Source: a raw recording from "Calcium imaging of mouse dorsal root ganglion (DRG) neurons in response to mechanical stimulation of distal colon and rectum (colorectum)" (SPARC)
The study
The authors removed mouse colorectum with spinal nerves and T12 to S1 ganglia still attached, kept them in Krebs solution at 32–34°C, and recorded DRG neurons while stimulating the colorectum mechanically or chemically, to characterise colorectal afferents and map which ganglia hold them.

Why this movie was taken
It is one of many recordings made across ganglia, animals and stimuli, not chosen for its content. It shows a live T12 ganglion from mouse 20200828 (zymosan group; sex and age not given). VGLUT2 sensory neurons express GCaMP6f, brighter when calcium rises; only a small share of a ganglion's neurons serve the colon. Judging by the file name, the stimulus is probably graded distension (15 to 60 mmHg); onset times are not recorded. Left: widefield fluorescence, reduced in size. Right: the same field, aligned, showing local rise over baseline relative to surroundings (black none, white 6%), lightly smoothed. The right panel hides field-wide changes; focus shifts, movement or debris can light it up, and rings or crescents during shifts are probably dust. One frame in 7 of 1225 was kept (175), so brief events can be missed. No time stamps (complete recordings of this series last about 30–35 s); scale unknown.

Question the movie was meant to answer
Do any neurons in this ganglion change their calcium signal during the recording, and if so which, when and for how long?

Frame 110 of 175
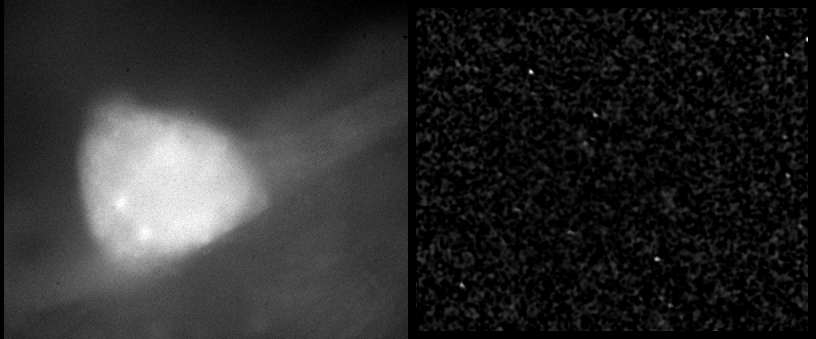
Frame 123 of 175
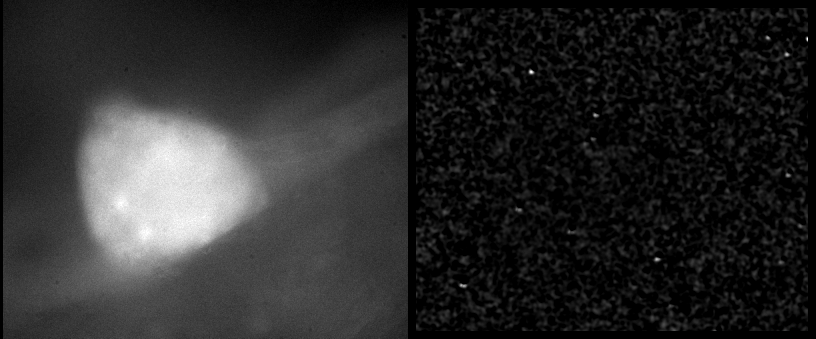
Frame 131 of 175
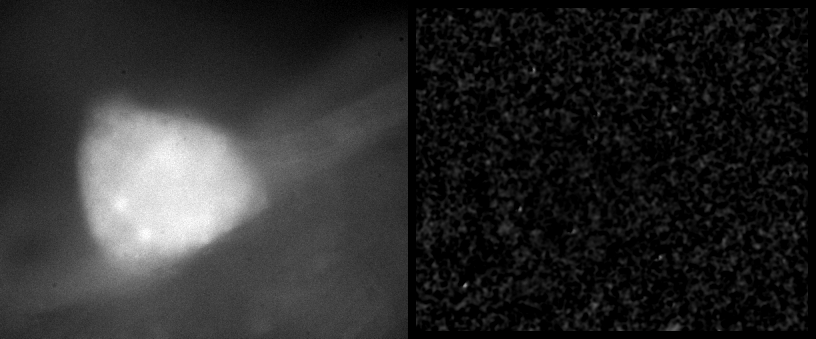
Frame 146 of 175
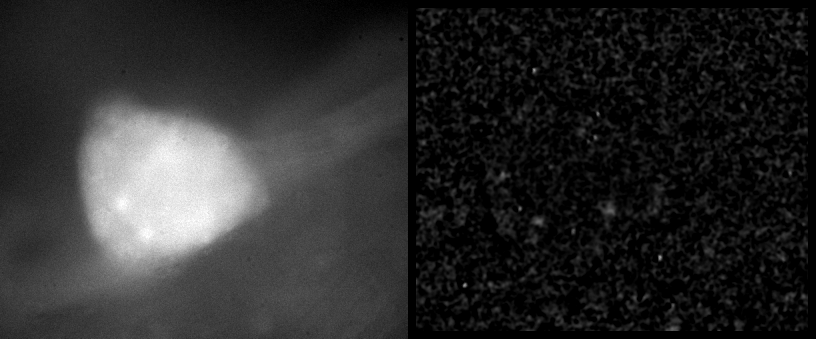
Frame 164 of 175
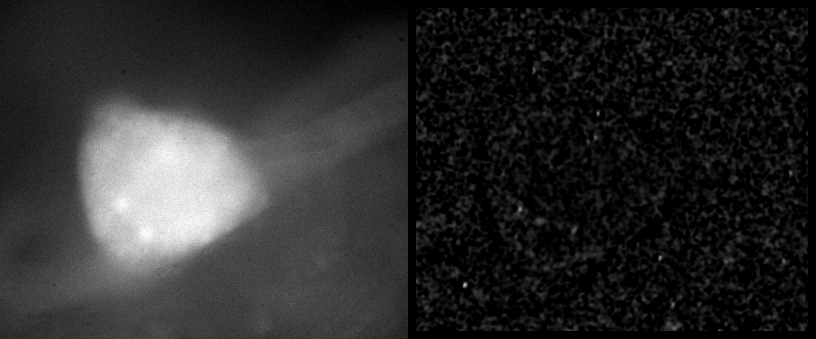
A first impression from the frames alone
Neuronal activity clusters after the last release, not during the pulls. Seen: three soma-sized rises start within about five kept frames (138-142), while the tissue lies at its resting position; four earlier displacements of increasing size produced no sustained rise. Known: stretch afferents usually fire at onset or during a hold. Inference: the delay of about 1.4 s after release (timing estimated from an assumed five-second step) suggests an indirect trigger, such as contraction of the emptied gut, afterdischarge of sensitised fibres, or recovery from traction block of conduction in the nerve. Chance spontaneous firing remains possible with one event.

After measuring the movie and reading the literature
Three neurons brighten late, perhaps after gut stretching
In one recording of a mouse sensory ganglion, three nerve cells brightened within a second or so of each other shortly after what is probably the last gut-stretching step, but none of the three positions did so in a second recording at another focus, so a link to the end of stretching is unproven.

Untested first: pressure was not recorded, and no unstimulated recording, same-focus repeat or full-rate data were available. The nearest repeat, the same ganglion at another focus, shows 0 of 3 positions responding.

What is seen: three spots in this T12 ganglion brighten late. They are the three strongest local rises of the movie (z 7.6-8.2), each about 2.2%, with half-rises at frames 138, 139 and 143. One decays by 143, one by 150, one lasts to the end. They are compact, inside the ganglion, present in unaligned data, and keep separate time courses while position is nearly flat. I take them as calcium signals (about 90%). Movement alone can give falls of z 7.1, but at step boundaries.

Tissue jitter gives a clock. Four agitated epochs of about 25 kept frames alternate with quiet gaps of about eight, and matching position shifts recur in other distension movies. This fits the published four-step protocol. The last epoch ends at 131, so the rises follow the probable last release by about 1-2 s. This is inference. It also revises the first reader: the displacements at 33, 65 and 98 are probably releases, and the tissue ends at a new position.

"Not during the pulls" holds for 2 of 3 cells, for sustained responses only; 3% synthetic rises were detected as well in steps as after them, 2% rises poorly in both. The upper cell rose about 0.8% in step 4, possibly with a movement contribution.

Is release the trigger? Half-rises within 5 frames have P about 0.003 by chance, but that window was chosen afterwards; any 15-frame span gives 0.025. In four other distension movies, 0 of 42 scan events are delayed post-release events and 6 lie near the last release, three of them in a movie confounded by movement. The two clearest cells, in a saline T13 ganglion, had also fired earlier. Spontaneous activity occurs in several movies. Release-related discharge (40%) and chance spontaneous firing (38%) are therefore nearly tied. Contraction is less likely: the ganglion did not move, and the group's 2019 bath held nifedipine, though the 2021 recipe lists none. Conduction block has no support.

The nearest paper, PMC7991386, classifies cells by responses during stimuli and mentions no post-release activity in the text read; its traces could not be viewed. What remains new is one unrepeated cluster of three cells.

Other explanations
1) Spontaneous firing, clustered by chance (about 38%, nearly equal to the leader). For: cells fire before stimulation in other5 and other4 and from the start in other3; in vivo, inflamed lumbar DRG has about 32% active neurons against 10% (PMC11017743); 0 of 3 positions rise in other2. Against: no sustained rise for over 130 frames in two cells, then three within 5 frames; P 0.001-0.025, post hoc.
2) Focus, movement or dust artefact (about 7%). For: falls of z 7.1 at step boundaries; bright somata lose about 1% after 131 and margins shift. Against: round interior blobs, three different decays, flat position, raw and aligned agree.
3) Contraction of the emptied gut (about 6%). For: muscular afferents respond to contraction (PMC6288476). Against: no ganglion displacement at 138-147 (an indirect measure of gut movement); the group's 2019 bath held nifedipine, though the 2021 recipe as printed lists none.
4) Release movement itself pulling the nerve (about 4%). For: relocation of about 0.9 px in x over 131-138. Against: similar or larger jumps, e.g. at 65 (1.1 px), gave no rise.
5) Frames 131-175 still stimulated (about 3%). Against: timing pattern across movies.
6) Recovery from conduction block by traction (about 2%). Against: nothing in three earlier gaps, which however last only about 8 frames.

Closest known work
Nearest: PMC7991386 (opened). Same preparation, sensor, stimulus, includes T12; reports activity during stimuli, nothing read on release. What is left as new is one unrepeated cluster of 3 cells after the probable last release.
PMC6513768 (opened): same group, L5-S1; 5-s steps, GCaMP6f recovery 1-2 s, Fig 3B trace not viewable; no after-response in passages read; nifedipine in bath.
PMC11017743 (opened): spontaneous DRG calcium activity, higher in inflammation; different ganglion and tissue; supports the spontaneous rival.
PMC6288476 (opened): review; afferents responding to stretch or contraction; no release-time firing in passages read.
PMC3791392 (opened): stretch-activated firing of colon endings under muscle block; endings, not somata.
PMC13254814 (opened): bladder afferents with emptying by valve; no off-response passage found.
Afterdischarge and off-responses of mechanosensory afferents are familiar to me only from memory here; searches 18, 28, 34, 35 gave no direct paper.

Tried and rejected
Phase-correlation tracking gave smaller shifts of opposite sign, biased toward zero by static dust (inference); replaced by least-squares tracking. Tall movies split wrongly in a check, corrected in a check. Margin traces such as (253,122) follow movement steps: edge effects. other2 events at 40, 73, 105 sit on step onsets with jumps up to 0.9 px and, at 40, a paired dark hole: treated as movement, though brief neural onset responses there are not excluded. Main-movie events at 106 and 131 sit on step boundaries. Ganglion-wide rise of 0.27% at 141-147, absent in nerve and background: too small to interpret. Frame-difference correlation main versus other2 at most 0.13: not shown to be simultaneous. 0.19% of ganglion pixels are near saturation. 
Processing: our right panel could not have created the rises, since they are in unaligned left-panel data. Keeping 1 frame in 7 cannot create multi-frame rises but can hide brief step responses and blurs onset order. Spatial reduction and widefield blur can merge neighbouring or deeper cells, so "one blob = one neuron" is inference.

